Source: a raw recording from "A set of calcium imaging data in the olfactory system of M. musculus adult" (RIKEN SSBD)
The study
In vivo two-photon GCaMP imaging of the adult mouse olfactory system (sensory neurons, their axon terminals in glomeruli, and mitral/tufted cells), comparing activity during nasal airflow and during odors at several dilutions.

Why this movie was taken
It is one trial of a concentration series with acetophenone, guaiacol and blank trials. The mouse is tracheotomized, with artificial sniffing at one cycle per 0.6 s (inferred). GCaMP3 reports calcium in mitral/tufted cells of the olfactory bulb (dendrites in glomeruli, inferred). Odor and dilution are read from the file label. Stimulus times are not recorded; onset at about 55 s is inferred from sampled trials of the series. Both panels show the same 493 x 24 µm strip, 0.66 µm per pixel, enlarged 3x. Top: fluorescence, lightly smoothed. Bottom: dF/F against the mean of 48-53 s, 4 µm blur, offset not subtracted: black no change, red +30%, yellow +80%, white +150% or more, blue -25%, cyan -50%. 208 frames, 0.105 s apart, each the mean of 3 scans, from 48.0 to 69.8 s of a 73 s recording. No motion or bleaching correction.

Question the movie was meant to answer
Does calcium along the strip change over the trial, and if so where, when and in which direction?

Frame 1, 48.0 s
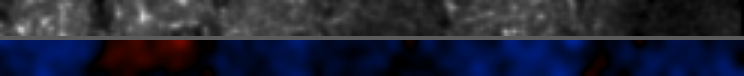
The strip crosses what are probably several glomeruli of the olfactory bulb, the ball-shaped tangles where sensory axons contact mitral and tufted cells. GCaMP3 sits in the mitral/tufted cells, so the textured bright patches are probably their dendritic tufts, and the darker gaps the tissue between glomeruli. Resting brightness reflects expression and focus as much as calcium, so only changes within a patch are informative.

From other work, sensory neurons expressing one receptor type converge on a given glomerulus and release glutamate onto its tufts, while periglomerular and short-axon interneurons restrain and time the output. Airflow alone can also drive some sensory neurons, giving many glomeruli a rhythm at the sniff rate, each with its own phase. Here a pump probably draws air every 0.6 s, and odor should arrive near 55 s. The trial asks which glomeruli are excited, suppressed or unaffected.

The tissue is now in its pre-odor state, but it is not uniform: the second patch from one end is modestly above its own 48–53 s mean, while most others are slightly below theirs. Because that mean spans about eight sniffs, this could be glomeruli caught at different phases of an airflow rhythm; spontaneous activity or slight movement could do the same, and one frame cannot tell.

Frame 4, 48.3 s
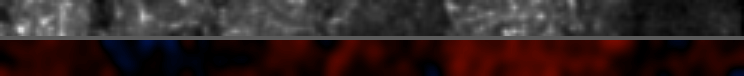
The mitral/tufted tufts are probably being driven by airflow patch by patch, at different delays. Over these 0.3 s, about half a pump cycle, GCaMP3 in the end patch goes from below its mean to clearly above it within 0.1 s, holds for one more frame, then falls most of the way back. The broad patch beyond the middle follows about 0.1 s later and is still raised at 48.3 s, while the second patch drops below its mean as its neighbours rise.

Each patch changes nearly as a unit, as expected if its tufts share one glomerulus's sensory input. Differing delays could reflect receptor type, position in the nose, or local inhibition; the second patch's dip may be inhibition or simply decay from an earlier peak.

The texture stays in place and neighbours change in opposite directions, making sideways movement unlikely; small shifts in depth remain possible, especially as the end patch's fall is quick for GCaMP3. Repetition every 0.6 s would support a sniff rhythm.

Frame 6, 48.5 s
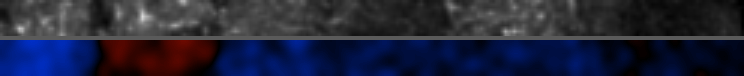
The mitral/tufted tufts are returning to roughly the pattern seen at 48.0 s, as a sniff-locked rhythm would predict: the second patch is above its mean again while nearly all the others are below theirs. The end patch goes first and deepest, already below its mean by 48.4 s and falling further by 48.5 s; the broad patch beyond the middle, the later riser, crosses below only at the last step. Its lag thus holds on the way down as well as up.

The second patch recovers by 48.4 s, so its dip was a brief trough. It runs nearly opposite to its neighbours, with sharp borders, as expected if glomeruli receive airflow input at different phases. Inhibition by interneurons could deepen the contrast, but calcium alone cannot show that.

One repeat is still weak evidence. A fall this fast is also steep for GCaMP3, so pump-linked shifts in focus, which could brighten one patch and dim others, remain possible.

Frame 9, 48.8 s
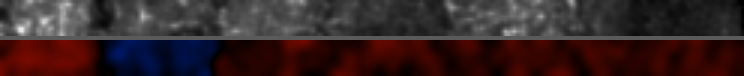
The mitral/tufted tufts are entering a second round of the same sequence, about 0.6 s after the first, which strengthens the case for a sniff-locked rhythm. The end patch again leads, climbing from its trough at 48.5 s to clearly above its mean by 48.7 s, then holding. The broad patch beyond the middle stays low through 48.6 s, reaches its mean at 48.7 s and rises above it only at 48.8 s. The second patch fades at 48.6 s and dips as the end patch rises, repeating its opposite phase.

The likely cause is airflow-driven sensory input reaching each glomerulus at its own delay. Pump-linked movement would share this period, so repetition alone does not exclude it; the repeated lag and stable texture argue against one uniform focus shift. The dim far end also rises slightly at 48.8 s, perhaps from diffuse neuropil or out-of-focus light. This is still before the inferred odor onset, so it belongs to the baseline.

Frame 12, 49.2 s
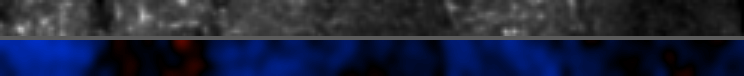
The mitral/tufted tufts are completing the falling half of a second cycle, returning to the pattern of about 0.6 s earlier, as expected if each airflow pulse briefly excites sensory axons and tuft calcium is then cleared. GCaMP3 in the end patch falls from above its mean at 48.8 s, through it at 48.9 s, to a trough still deepening at 49.2 s. The second patch recovers to its mean at 48.9 s, peaks weakly at 49.1 s and is already fading, again opposite to its neighbours.

The order is less clear-cut than before: the end patch and the broad patch beyond the middle both reach their means at about 48.9 s, so the lag I described on the way down is at most about one frame here. The dim far end stays slightly raised at 48.9 s and falls last.

Two similar cycles support a sniff-locked baseline, against which an odor response should be judged as a change in amplitude, mean level or timing. Pump-linked focus shifts remain a possible contributor.

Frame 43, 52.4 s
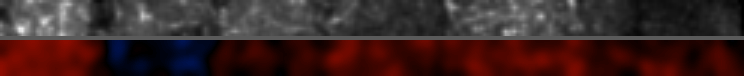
The mitral/tufted tufts are still in the airflow-driven baseline state three seconds on, with no sign yet of an odor response. The end patch peaks near 51.8 s, bottoms at 52.1 s and is high again at 52.3–52.4 s, close to the 0.6 s pump cycle and over a similar range as before. The second patch still runs opposite, strongest at 52.1 s and slightly below its mean now. The difference from 49.2 s is therefore mainly one of sniff phase.

The order of the rise has also persisted: the end patch is above its mean at 51.7 s while the broad patch beyond the middle is still low, reaching its own rise by 51.8 s. The dimmer tissue before that patch falls early at 51.4 s and rises before the third patch at 52.3 s, so it may hold another glomerulus with its own delay.

The end patch's lead, on average only about 0.05 s, is steady here but probably not a fixed property of its input: in the no-odor trial of this strip it follows the broad patch by about as much. The second patch's opposition recurs there, so it more likely reflects lasting differences in airflow input or local inhibition, though pump-linked focus shifts could also repeat. Peak sizes vary between cycles, so a single larger peak would not establish an odor response.

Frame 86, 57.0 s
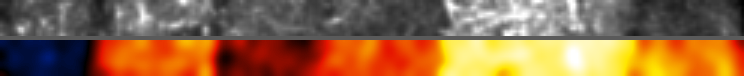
Odor has probably reached the nose: mitral/tufted tufts have gone from small sniff-locked swings to strong, glomerulus-specific excitation, arriving in two waves. At about 55.2 s GCaMP3 jumps in the third patch, its dimmer neighbour and, less, the end patch, and a frame later in the broad patch. By 55.8 s all but the end patch are 110–145% above their means with the texture in place, so a focus shift is an unlikely cause. The second patch and the far end join only at 55.8–55.9 s, one pump cycle later, as if they needed a second sniff. The far end then pulses at 56.1 and 56.6 s, which suggests its own glomerulus rather than the diffuse signal I proposed earlier; the second patch ripples up to about +60%.

The first-wave glomeruli then diverge. The third patch starts highest and decays almost to its mean by 57.0 s, and its dimmer neighbour falls less. The broad patch stays high and peaks again near 56.5 s, so drive continues and the decay is local, perhaps receptor adaptation or interneuron inhibition.

The end patch rises to about +55%, then sinks slightly below its mean from 56.6 s, no deeper than a baseline trough. Its rise may not be specific to this odor: it also jumps about 50% at 55.8 s in the no-odor trial, perhaps from residual odor or the switch in airflow.

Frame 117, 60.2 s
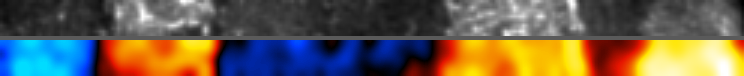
The mitral/tufted tufts have split into opposing sustained states, some excited and others suppressed. GCaMP3 in the end patch fell past its baseline-trough depth after 57.0 s and has been about 40–50% below its mean since about 58.3 s; the third patch is about 15% below and its dimmer neighbour 5–15%. All three have nearly lost their sniff-linked swings while neighbours still pulse, so the baseline swings were probably mostly calcium rather than pump-linked movement.

All three were excited first, so adapted sensory input is a likely cause, and interneuron inhibition could add to it. In other mice, suppressed mitral/tufted calcium nearly always came with reduced glutamate release onto the tufts (PMC8059884). Bleaching or drift fits poorly, since neighbours stay bright with their texture in place and the no-odor trial shows no such fall.

The second and broad patches remain excited and now ripple together, dipping near 59.2 and 59.8–59.9 s, whereas at baseline they ran opposite. Odor has therefore probably changed timing as well as level, mainly in the second patch. The far end is stronger than at 57.0 s and dips about a frame later.

The broad patch is nevertheless weakening, its sniff peaks down from about +130% near 56.6 s to about +75%. Its margin toward the far end has dropped much further, from a similar peak to about +20%, so what I treated as one patch probably contains two glomeruli.

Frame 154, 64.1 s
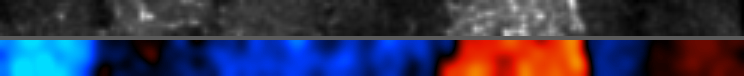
The excitation has largely collapsed while the suppression has persisted and spread, as expected if odor drive ended near 61.6 s, though offset is not recorded. The last strong pulses in the second patch and far end come at about 61.4 s. In the no-odor trial the end patch's response stops near 62 s too, so stimulus delivery probably ended about then. The far end's GCaMP3 has fallen from above +100% to slightly above its mean, and the second patch from strong excitation to just below its mean. The margin beside the broad patch is now also below its mean with a sharp border, supporting a separate glomerulus there.

Only the broad patch stays well raised. It sinks to about +20% at 61.7 s, then rebounds to about +40% at 62.3 s and keeps rippling near 0.6 s, so indicator decay alone cannot explain it; lingering odor or sustained sensory drive probably can. Its rhythm has also shifted: the far end still peaks at its usual point in the pump cycle, at 63.3 and 63.8 s, but the broad patch is now lowest there, about half a cycle from its own baseline timing.

The end patch remains 40–50% low, and the third patch and its neighbour have sunk further, all nearly without rhythm. Since other glomeruli still pulse, airflow has not stopped. Adapted sensory input or lasting interneuron inhibition is likely.

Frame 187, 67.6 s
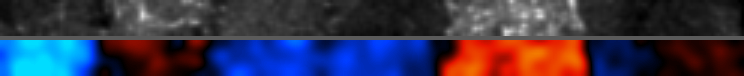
The mitral/tufted tufts have reached a lasting after-state rather than returning to baseline, with each glomerulus's level little changed over 3.5 s. The broad patch still pulses with the pump, high near 66.5, 67.1 and 67.6 s and low near 66.9 and 67.4 s, yet even its troughs stay above its mean. It is therefore probably still receiving rhythmic sensory drive, perhaps from odor lingering in the nasal mucus, on top of raised tonic activity.

The second patch has recovered slightly and now ripples weakly around its mean, in step with the broad patch rather than opposite as at baseline. The second patch itself, however, is back at the point in the pump cycle where it peaked before odor; the broad patch is the one that stays about half a cycle from its own baseline timing. The far end, which has kept its timing, remains slightly raised and is strongest near 66.7–66.9 s, as the broad patch bottoms. The broad patch's shift could mean that airflow drive to it has adapted and odor-related drive now peaks at another moment, but that is a guess.

The end patch stays 40–50% low, and the third patch and its neighbour remain suppressed, all nearly without rhythm. Desensitized sensory neurons no longer answering airflow, or persistent inhibition, perhaps maintained by glomeruli still active, could explain this; calcium in the tufts cannot separate them.

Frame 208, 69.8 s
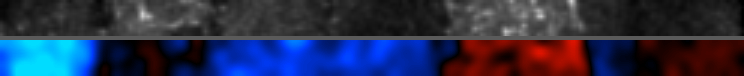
The mitral/tufted tufts remain in the after-state, and the broad patch's fainter signal at 69.8 s is a sniff trough rather than recovery. Its GCaMP3 peaks near 69.0 and 69.5 s, at least as high as at 67.6 s, and dips near 68.6, 69.3 and 69.8 s. Most of the patch stays above its mean even then, though one small area falls to it, so rhythmic drive probably still rides on raised tonic activity.

The second patch rises and falls in step with the broad patch, returning to about its mean now. The far end is strongest at 69.3 s, when the broad patch is low, but only weak at the 68.6 and 69.8 s troughs, so the size of its pulses is variable.

The end patch stays 40–50% low, and the third patch and its neighbour remain suppressed, with almost no pulse. Adapted sensory input or persistent inhibition still fits, and neither shows recovery by the end of this record. Slow drift does not fit: in the no-odor trial of the same strip every patch is within about 5% of its baseline over these last seconds and still swings with the pump, so the suppression is an aftereffect of odor.

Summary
Mitral/tufted tufts in each glomerulus pool input from sensory axons, while local interneurons restrain them. From 48.0 to about 55 s, GCaMP3 in most glomeruli swung modestly with the roughly 0.6 s pump cycle. The end patch led the broad patch by about 0.05 s, and the second patch ran opposite, probably reflecting different airflow drive or inhibition.

From about 55.2 s the third patch, its neighbour and the broad patch were strongly excited, probably by odor, and the end patch more weakly. The second patch and far end followed one pump cycle later, at 55.8–55.9 s. The far end pulsed once per sniff and dropped sharply near 61.6–61.8 s, suggesting about 6 s of odor drive. Meanwhile the third patch and its neighbour went from excitation to suppression, and the end patch fell 40–50% below its mean by about 58.3 s.

After the far end dropped, the second patch returned near its mean, while the broad patch stayed raised and pulsing at a shifted point in the cycle. Suppressed glomeruli had not recovered at 69.8 s.

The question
Yes, calcium changes, in place-specific directions. Small sniff-linked swings (48.0, 48.8, 52.4 s) give way to strong excitation from about 55.2 s in the third and broad regions and, a cycle later, in the far end and, more moderately, the second patch. By 60.2 s the end patch, the third patch and its neighbour are suppressed; at 64.1 and 69.8 s they remain so, with only the broad patch clearly raised.

The movie answers where, when and in which direction clearly. In the no-odor trial of the same strip, only the end patch responds clearly (up to about +50%, 55.7–62 s) and nothing is lastingly suppressed. The other strong responses and the suppression therefore depend on odor, while the end patch's first rise may partly not. Why is answered only partly: odor times are not recorded, and tuft calcium cannot separate inhibition from lost sensory input. The baseline swings are probably mostly calcium, since they vanish in suppressed glomeruli while neighbours still pulse, though depth movement was not measured.

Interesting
1. Suppression outlasts excitation. The end patch stays 40–50% low, nearly without rhythm, about 8 s after the far end drops; it does the same with acetophenone at 1:2700. This implies substantial calcium at rest, probably maintained by airflow drive. I am confident of the drop, less sure of its cause. Adapted input is favoured by other work, where suppressed mitral/tufted calcium nearly always came with less glutamate (PMC8059884) and habituation after longer odor arose mainly in the sensory neurons (PMC4585128). Imaging sensory terminals in the same glomeruli, or blocking GABA receptors locally, would test it.

2. Glomeruli adapt differently. The third patch loses its excitation within about 2 s of onset, the far end pulses steadily for nearly 6 s, and the broad patch, though weakening, outlasts it. At 1:2700 the third patch is again brief, but the broad patch ends with the odor and is then suppressed, so its persistence here may need the higher dose. Receptor sensitivity, odor retention in mucus or inhibition could explain this; imaging axon terminals across dilutions and durations would test it.

3. Sniff timing is rearranged, in two steps. During odor the second patch moves to pulse with the broad patch. Afterwards the second patch is back at its own baseline timing, while the broad patch runs about half a cycle from its own; the far end keeps its timing throughout. In the no-odor trial the second patch stays opposite the broad patch throughout. I am fairly sure of the shifts, but their cause is a guess. Faster, motion-corrected imaging with a recorded pump signal, repeated odor trials and a changed pump rate would test it.

